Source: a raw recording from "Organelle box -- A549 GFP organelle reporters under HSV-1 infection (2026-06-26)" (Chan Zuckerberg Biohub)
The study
Live human A549 lung adenocarcinoma cells, each well carrying one GFP-tagged organelle marker, are filmed uninfected or with mCherry-tagged herpes simplex virus 1 at MOI 3 on a spinning-disk confocal.

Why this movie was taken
It is one of 9 uninfected control fields (well A3) for the SLC3A2 marker, to set beside 32 infected fields (wells B3, C3) with the same layout and fixed contrast. Top left: GFP-SLC3A2 (plasma membrane marker), the archive's maximum projection, which may not span the whole cell depth. Top right: label-free phase, one plane. Bottom left: the virus's mCherry channel, one plane; no virus was added here. Bottom right: Hoechst (DNA), one plane. Seven frames, at 0, 3, 6, 9, 12, 15 and 18 h after virus was added to the infected wells; 0.352 µm per pixel. Cells can move, divide or detach unseen between frames. Fluorescence is shown reduced in size with gamma 0.7, and the brightest parts can saturate. Bleaching, drift and focus are not corrected. Fields of one well may overlap and are not independent replicates. The field was not chosen for any event.

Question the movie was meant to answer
Without virus, what do the cells, their SLC3A2 signal and their nuclei look like over 18 h, as a baseline for infected wells?

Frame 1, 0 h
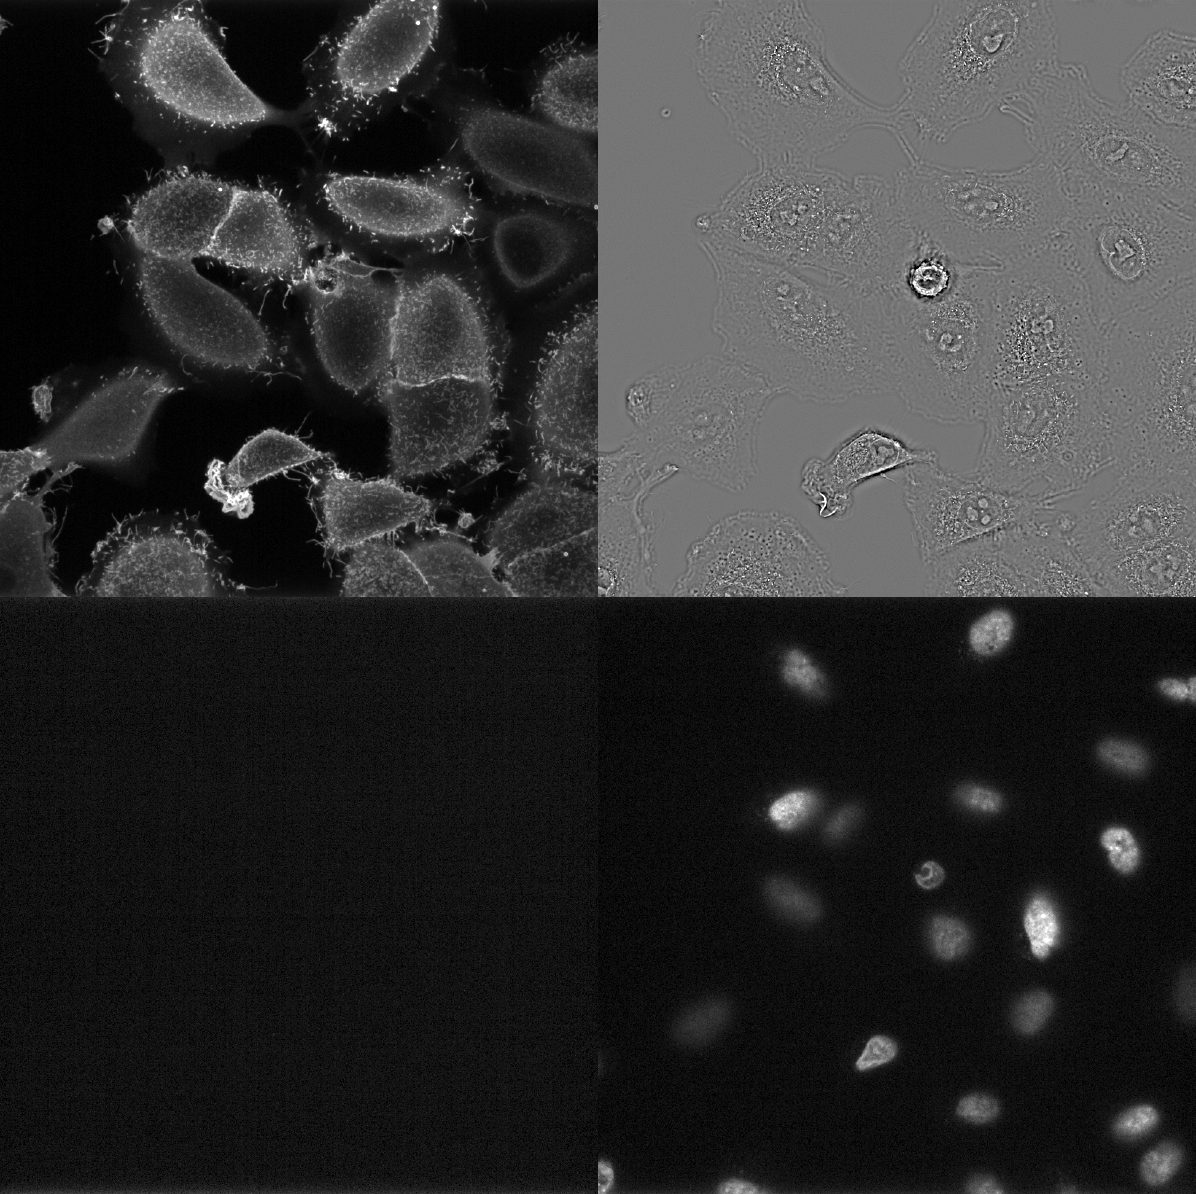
These A549 cells, a lung adenocarcinoma line, grow as a subconfluent epithelial sheet of small islands and loose single cells. SLC3A2 (CD98 heavy chain) is a single-pass glycoprotein that carries amino acid transporters such as LAT1 to the surface and, in other work, binds integrin β subunits and supports adhesion signalling. Its GFP tag therefore reports both surface membrane and the supply of a nutrient-transport complex. Herpes simplex virus 1 remodels membranes and nuclei, so this virus-free field shows what the cells do unaided over 18 h.

At the start most cells are well spread and in interphase, with oval Hoechst-stained nuclei and prominent nucleoli in phase. SLC3A2 marks short surface projections, probably microvilli and filopodia, and bright seams where neighbours press their membranes together. The thin lamellae seen in phase reach well past the bright cell bodies, where the tag is faint, perhaps because the projection misses some of the basal membrane. Tag level differs between cells. One compact cell gathers intensely labelled, folded membrane at one end, suggesting ruffling or retraction. A small rounded body in the central group has ring- or crescent-like DNA and is probably a dying cell, so some death exists without virus. The mCherry channel is empty, as expected.

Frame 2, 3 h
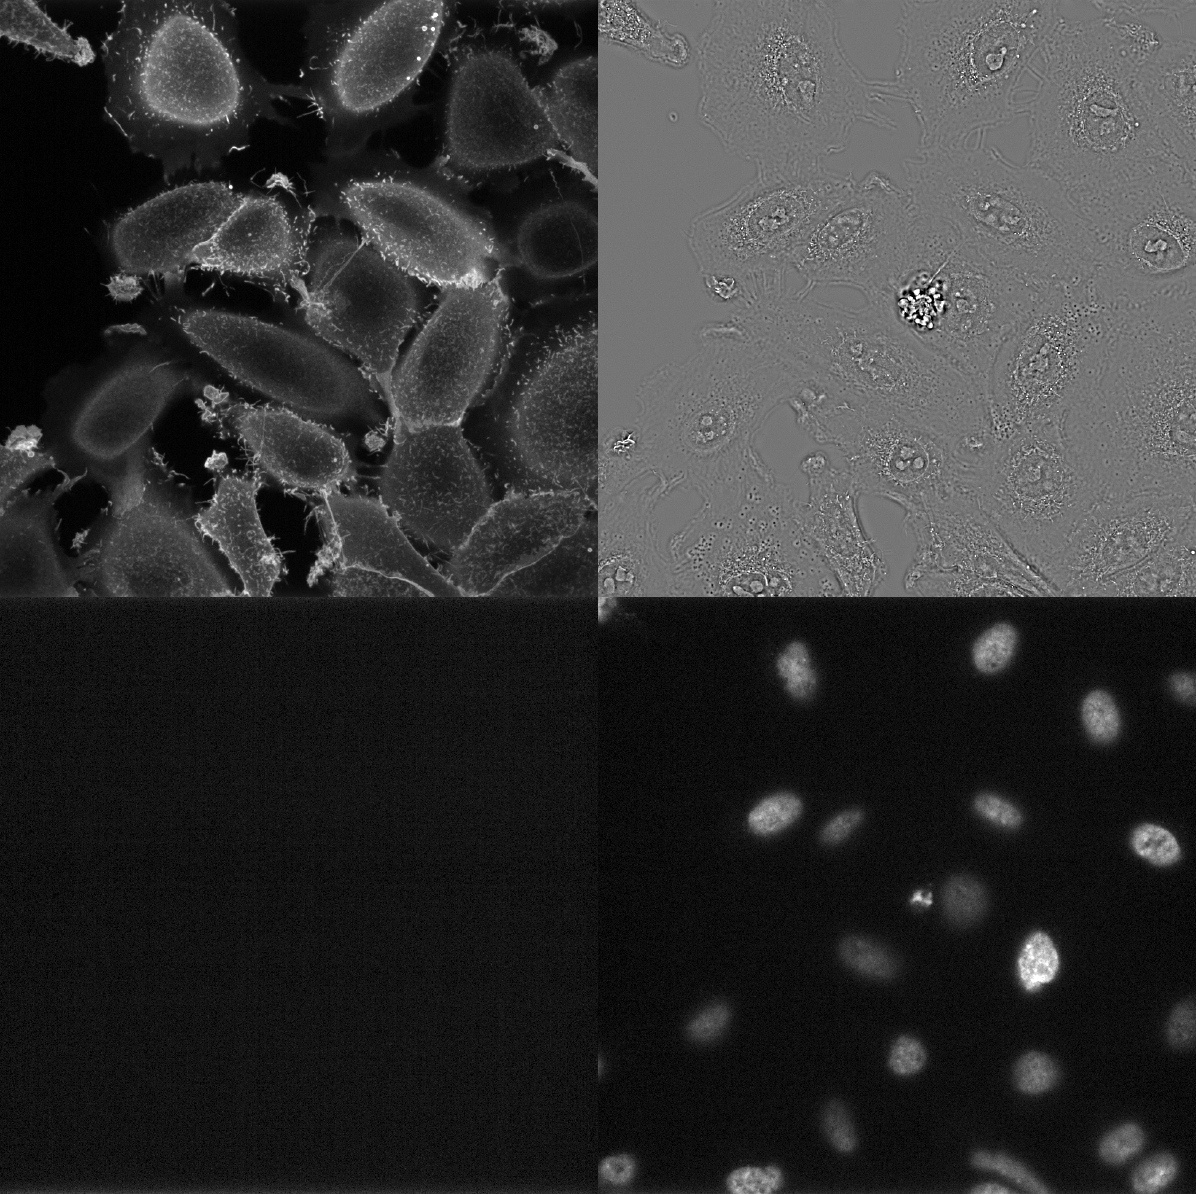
Over these 3 h the epithelial islands loosen and rejoin as cells crawl and spread, so contact remodelling is normal here without virus. The elongated cell in the central group shifts by more than a nuclear length. Its neighbours partly lose a shared SLC3A2 seam while keeping another, and one gains a bright new contact at its upper end. Gaps in the lower field are narrower. SLC3A2-rich tufts along the thin lamellae are probably membrane ruffles or retraction sites, though shed remnants could look similar.

The compact, ruffled cell is gone as such; more spread cells with interphase nuclei lie nearby. It probably respread, but the 3 h gap leaves its identity uncertain.

The dying cell is now a granular body, and its ring-like DNA has become small, bright clumps. This order supports apoptosis, in which peripheral chromatin condensation precedes nuclear collapse. The other visible nuclei remain in interphase. One at the lower edge, in a large flat cell only partly in the field, already carries a side lobe, so uneven nuclei are present early without virus. mCherry stays empty.

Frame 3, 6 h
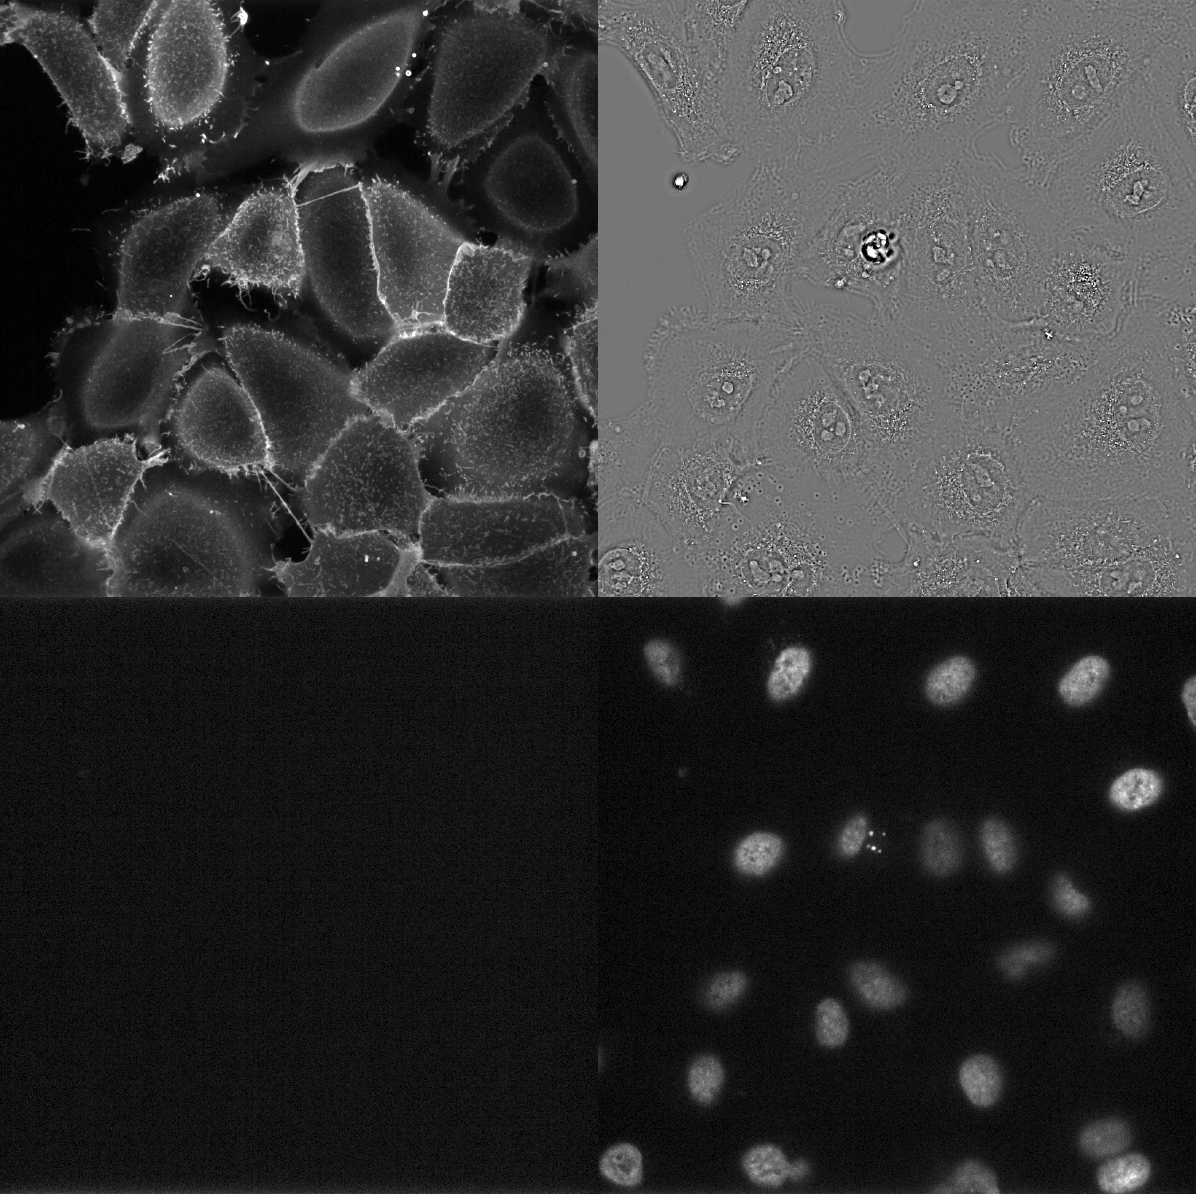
The epithelial sheet tightens as cells move together and build contacts. The central cells now share long, straight SLC3A2-rich seams, where two membranes probably press together, and the lower gaps have shrunk. Thin SLC3A2-positive tethers still link some cells, probably retraction fibres left as they moved. Most isolated tufts have disappeared, fitting dynamic ruffles or washed-away remnants. A cell has crawled in from the upper edge.

The strongly Hoechst-stained nucleus right of centre is no longer seen; two dimmer, notched nuclei lie nearby in adjoining cells. They may be daughters of an unseen division, but migration could also explain them. Bent nuclei therefore occur without virus.

The apoptotic body is more compact, its DNA reduced to a few dots, and it now overlaps a neighbouring cell beside that cell's intact nucleus. Engulfment is plausible, but it could be lying on top.

A barely visible mCherry spot matches a phase-bright particle in open space, probably autofluorescent debris. The cells themselves remain mCherry-negative.

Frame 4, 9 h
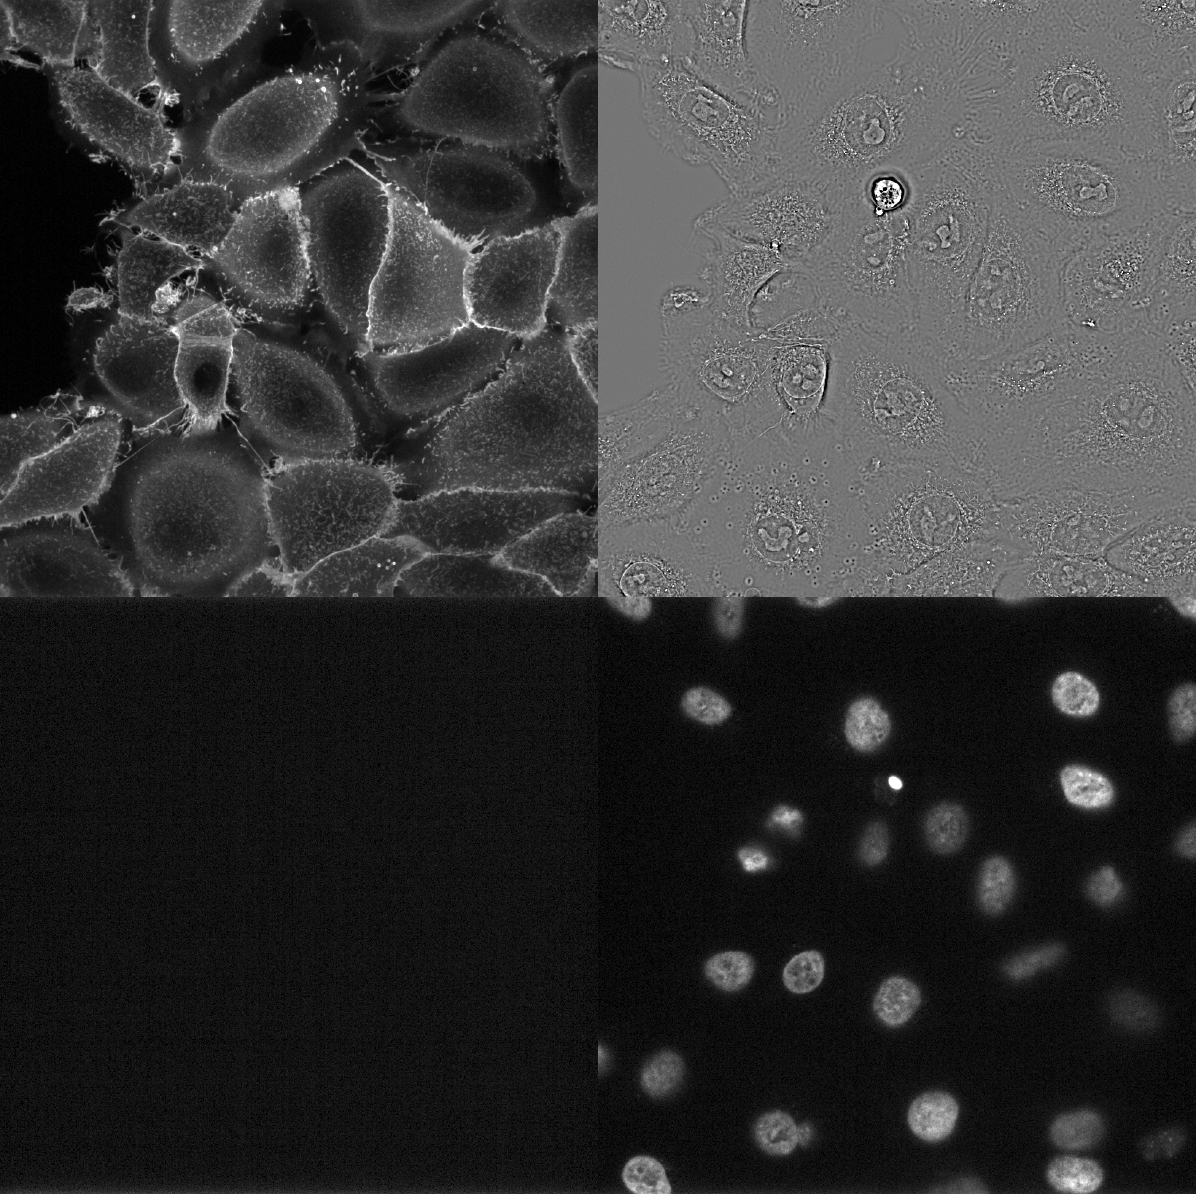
An A549 cell at the open edge of the sheet has probably divided. Where one large interphase nucleus lay at 6 h, two smaller cells now meet along an SLC3A2-lined border, each with a small, irregular, strongly Hoechst-stained nucleus. Paired compact chromatin fits telophase or early G1, before the nuclei expand, although mitosis itself fell between frames. Such nuclei must not be mistaken for a viral effect.

Just below, a neighbour has narrowed and moved upward, with SLC3A2-rich fibres at its lower end that are probably retraction fibres. Its nucleus keeps clear nucleolar voids, so it looks contracted rather than dying. A tagged fragment without visible DNA at the open edge may be cast-off membrane.

An apoptotic body now sits at the upper edge of the cell it overlapped, weakening the engulfment idea. It holds one intense DNA mass rather than dots, so it may be a different body. A nucleus near the lower edge keeps a small side lobe, probably a bleb or micronucleus. mCherry stays empty.

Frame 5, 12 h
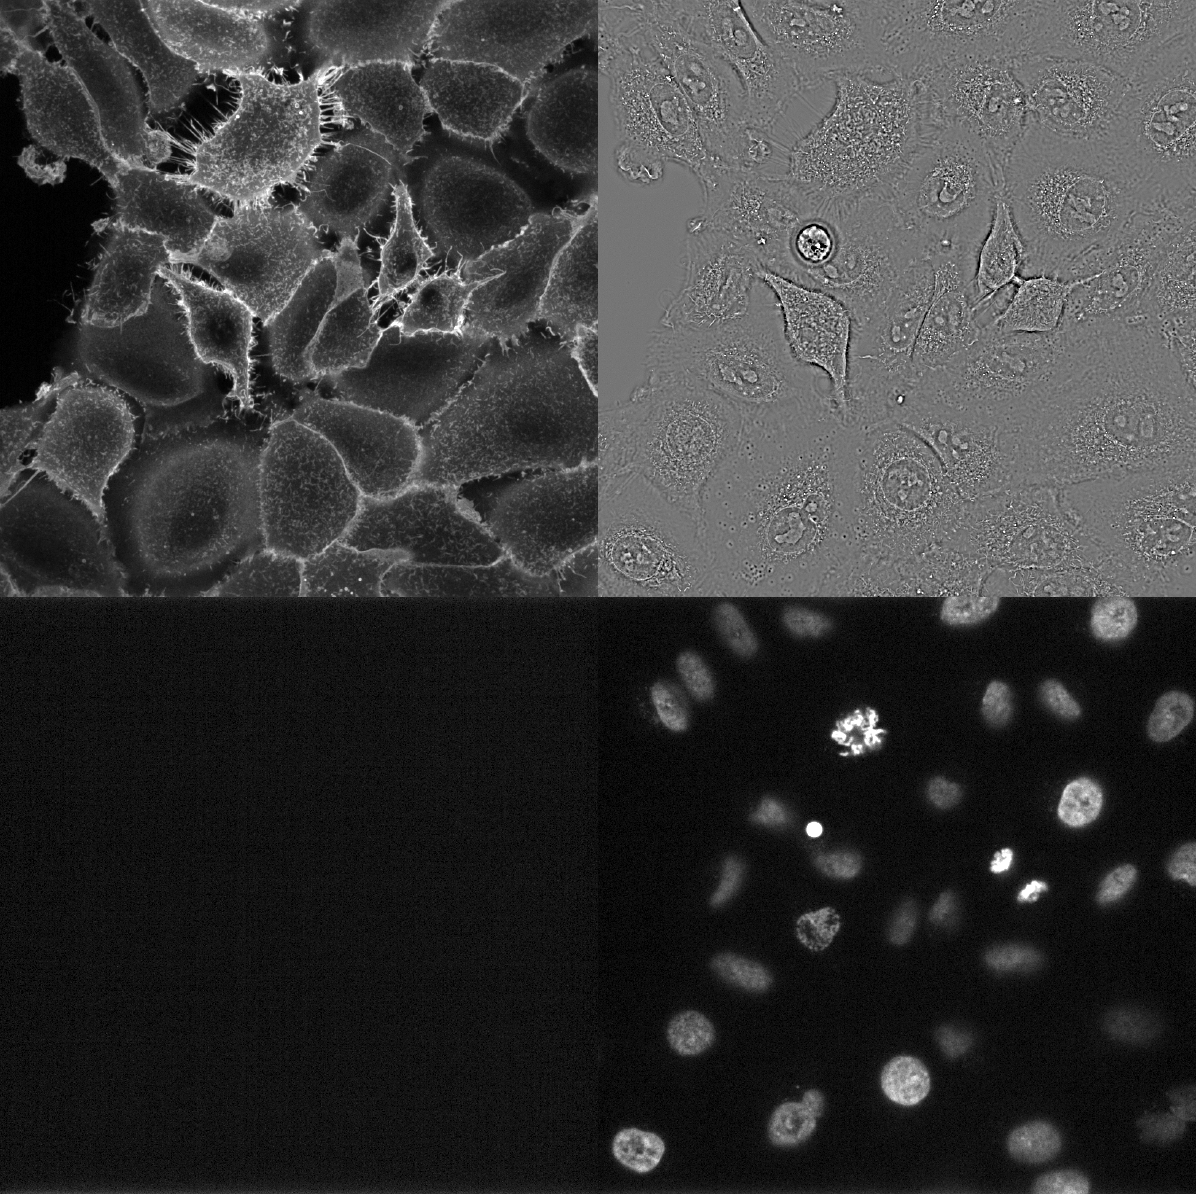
The sheet is actively dividing: three cells are caught at successive mitotic stages. An elongated cell holds thread-like chromatin within a still nucleus-shaped outline, fitting prophase; it may be the narrowed neighbour seen at 9 h, whose contraction could then have been early mitotic retraction. Above it, the large interphase cell has reached prometaphase, its chromosomes resolved in an open ring and its nucleoli lost. It has pulled in its margins, leaving SLC3A2-rich retraction fibres, and its brighter signal probably reflects folded membrane rather than new protein. To the right, two small, spiky cells with compact DNA are in telophase. They lie where an SLC3A2-rich cell sat at 9 h, probably their parent.

The probable daughters from 9 h now have dimmer, less compact nuclei, supporting chromatin decondensation into G1. At upper right, two adjoining cells with smaller nuclei replace one large nucleus, probably another division.

The apoptotic body, still with one DNA mass, remains at the margin of what is probably the same projection-rich neighbour, so it may be held there; whether inside or on top is not resolved. At the right edge, two faint nuclei lie in one SLC3A2 outline, probably a binucleate cell. The lobed nucleus persists, and mCherry stays empty.

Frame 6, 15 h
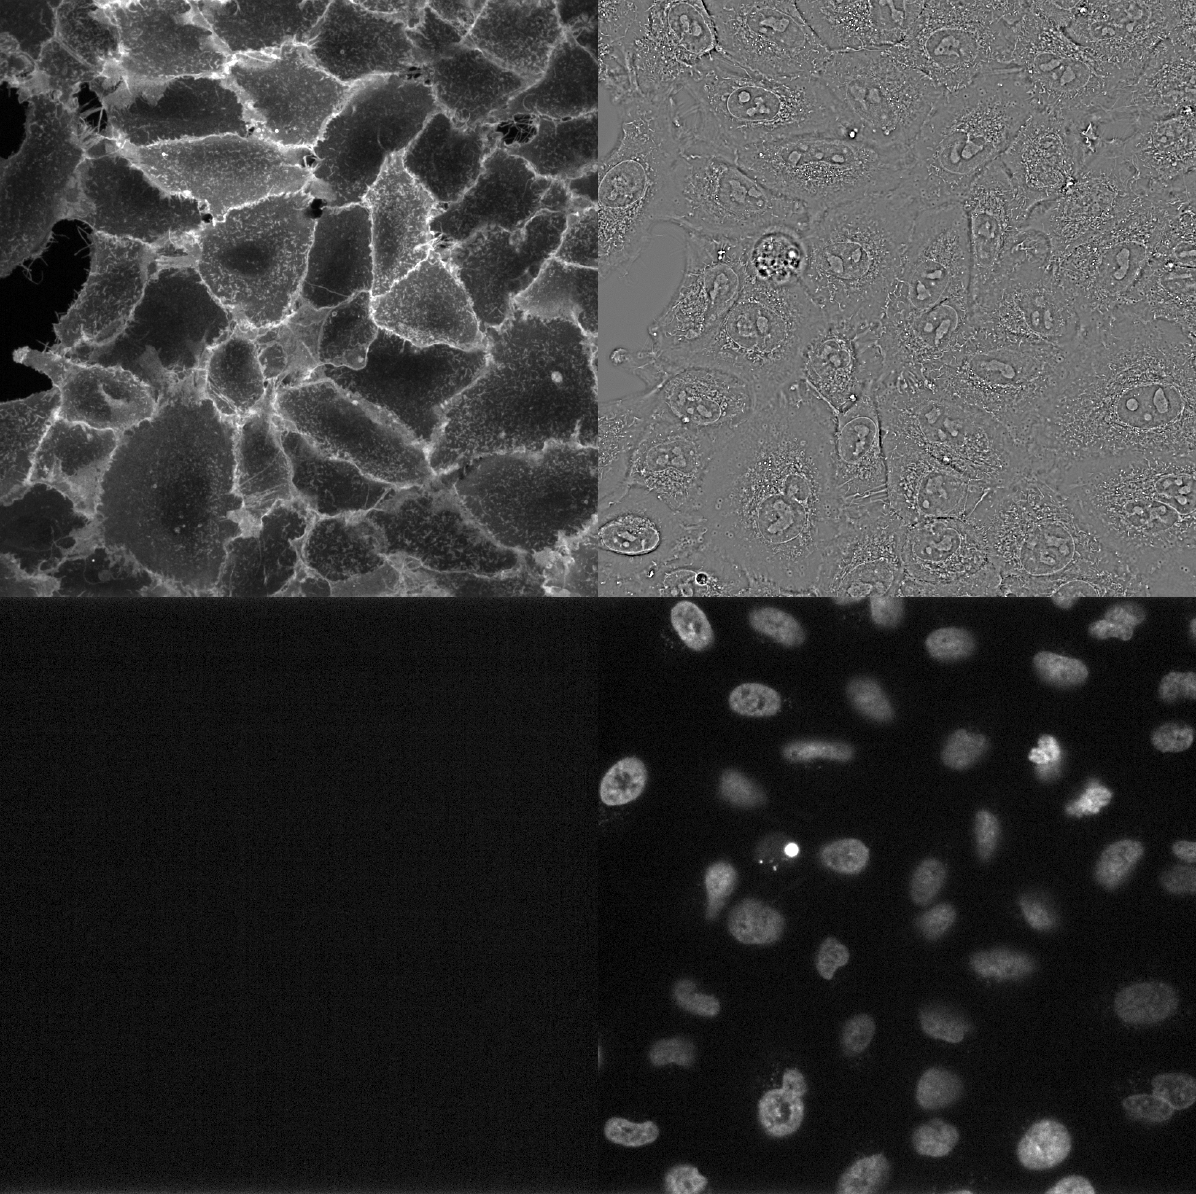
Several divisions are completing, and their products are rebuilding the sheet. The telophase pair from 12 h has probably respread into two SLC3A2-bright cells sharing a seam, their nuclei now decondensed as in early G1. No prometaphase or prophase figure remains. Two small cells with small nuclei lie near the former prophase cell, which supports that reading. Where the ring-stage cell stood, two SLC3A2-bright cells now adjoin, each with a decondensed nucleus. One carries bright puncta like those seen in that cell before mitosis, so they are probably its daughters.

To the upper right, two bright, lumpy nuclei replace one large nucleus, fitting late telophase or early G1. Lower in the sheet, a large, strongly Hoechst-stained nucleus, probably in G2 at 12 h, has also been replaced by two smaller ones, and paired smaller nuclei near the open edge suggest another unseen division. Nuclei rise from roughly 34 to 44 or more, though migration may contribute.

SLC3A2 now outlines nearly every cell in ruffled seams and overlapping lamellae, and its mean signal over cell-covered area is about a fifth higher than at 12 h. Two other uninfected fields of this well show no such step, so the rise is local, probably from crowding and respreading cells; a local focus change could add to it. The apoptotic body is larger and granular, with small DNA fragments beside its main mass, suggesting continued breakdown. The lobed nucleus persists, and mCherry stays empty.

